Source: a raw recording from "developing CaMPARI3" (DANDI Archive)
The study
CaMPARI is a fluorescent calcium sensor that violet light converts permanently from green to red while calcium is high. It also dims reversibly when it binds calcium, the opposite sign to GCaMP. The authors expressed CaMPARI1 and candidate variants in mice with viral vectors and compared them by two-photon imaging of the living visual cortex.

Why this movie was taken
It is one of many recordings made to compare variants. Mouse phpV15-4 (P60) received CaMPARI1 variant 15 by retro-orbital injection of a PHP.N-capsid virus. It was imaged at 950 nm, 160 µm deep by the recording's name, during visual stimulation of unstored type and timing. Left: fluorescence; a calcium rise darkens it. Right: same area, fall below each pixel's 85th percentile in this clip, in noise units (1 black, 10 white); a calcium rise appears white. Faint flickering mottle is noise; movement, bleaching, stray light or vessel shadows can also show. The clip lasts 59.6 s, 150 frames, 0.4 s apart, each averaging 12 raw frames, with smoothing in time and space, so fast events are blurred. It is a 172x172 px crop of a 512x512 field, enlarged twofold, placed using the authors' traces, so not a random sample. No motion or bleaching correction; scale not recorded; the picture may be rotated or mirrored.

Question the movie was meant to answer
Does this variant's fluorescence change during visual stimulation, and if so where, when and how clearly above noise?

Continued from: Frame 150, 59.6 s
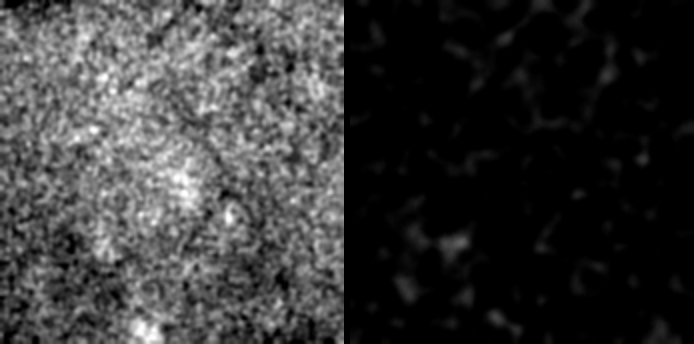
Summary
When a cortical neuron spikes, calcium enters through voltage-gated channels, and pumps and exchangers then remove it. Calcium-bound calmodulin in CaMPARI dims the fluorophore, so activity appears as a reversible darkening. One sensor-filled neuron beside the central structure probably showed this six times. A weak dimming came first, deepest near 17.5 s. A strong rise began about 21 s, with a plateau near 24 s, about half the recovery by 26.0 s and a tail that had not ended when a weaker rise began near 29 s. Another moderate rise had two peaks, at 38.0 and 40.4 s. Strong rises followed, with a plateau near 48 s and full recovery by about 51 s, and with a peak near 56 s and incomplete recovery at 59.6 s. The neuropil dimmed faintly every 8 s, starting near 5, 13, 21, 29, 37, 45 and 53 s, usually recovering before the soma. Return toward baseline argues against bleaching, and the field did not shift sideways. Small focal shifts remain a rival.

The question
Largely answered for one cell. Variant 15's fluorescence very probably changes with calcium in one resolved neuron. Its soma fades while a compact, matching fall develops, clearly above noise around 21.6–26, 46.4–50 and 54–59 s, and modestly near 17–18, 29.2–31.6 and 37.6–41 s. The fall outlasts the surrounding mottle and the soma returns in place, favouring calcium over movement. The edge structure dims more weakly near 24, 30, 40, 47–50 and 53–58 s without moving sideways, so it is a probable but unproven second responder. The central structure shows no convincing response. Stimulus timing is not stored, but visual drive is likely: a second recording from this mouse has the same 8 s neuropil rhythm, at nearly the same phase of its recording clock. One chosen crop says nothing about how many cells respond.

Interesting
1. The 8 s rhythm fits a 4 s grating plus 4 s of grey, one timing used in earlier CaMPARI recordings (PMC9871923). The neuron responds in six of seven cycles but with different sizes, which could reflect direction tuning, trial-to-trial variability or arousal. I am confident of the spacing and fairly confident that a stimulus sets it. Aligning traces to logged stimuli, with blank trials, would test it. Four recordings from other mice lacked so strong an 8 s rhythm.

2. The neuropil dims broadly in each cycle, including the one near 5 s when this soma stays bright. Shared input could raise calcium in many processes. Blood is a strong rival, because gratings also dim calcium-insensitive GFP in this cortex (PMC12119086). Confidence in calcium as the cause is low. A calcium-insensitive second fluorophore would separate them.

3. The three strong responses recover differently. After the first, brightness began returning promptly but stayed well short of baseline for four seconds. The decline from 48 s began slowly, then finished quickly and completely by 51 s; the last also began slowly. Late spiking, different calcium loads or CaMPARI1's slow calcium release (PMC6202339) could contribute. Confidence is moderate for the difference and low for its cause. Simultaneous cell-attached recording with unaveraged imaging would distinguish firing from sensor or clearance kinetics.

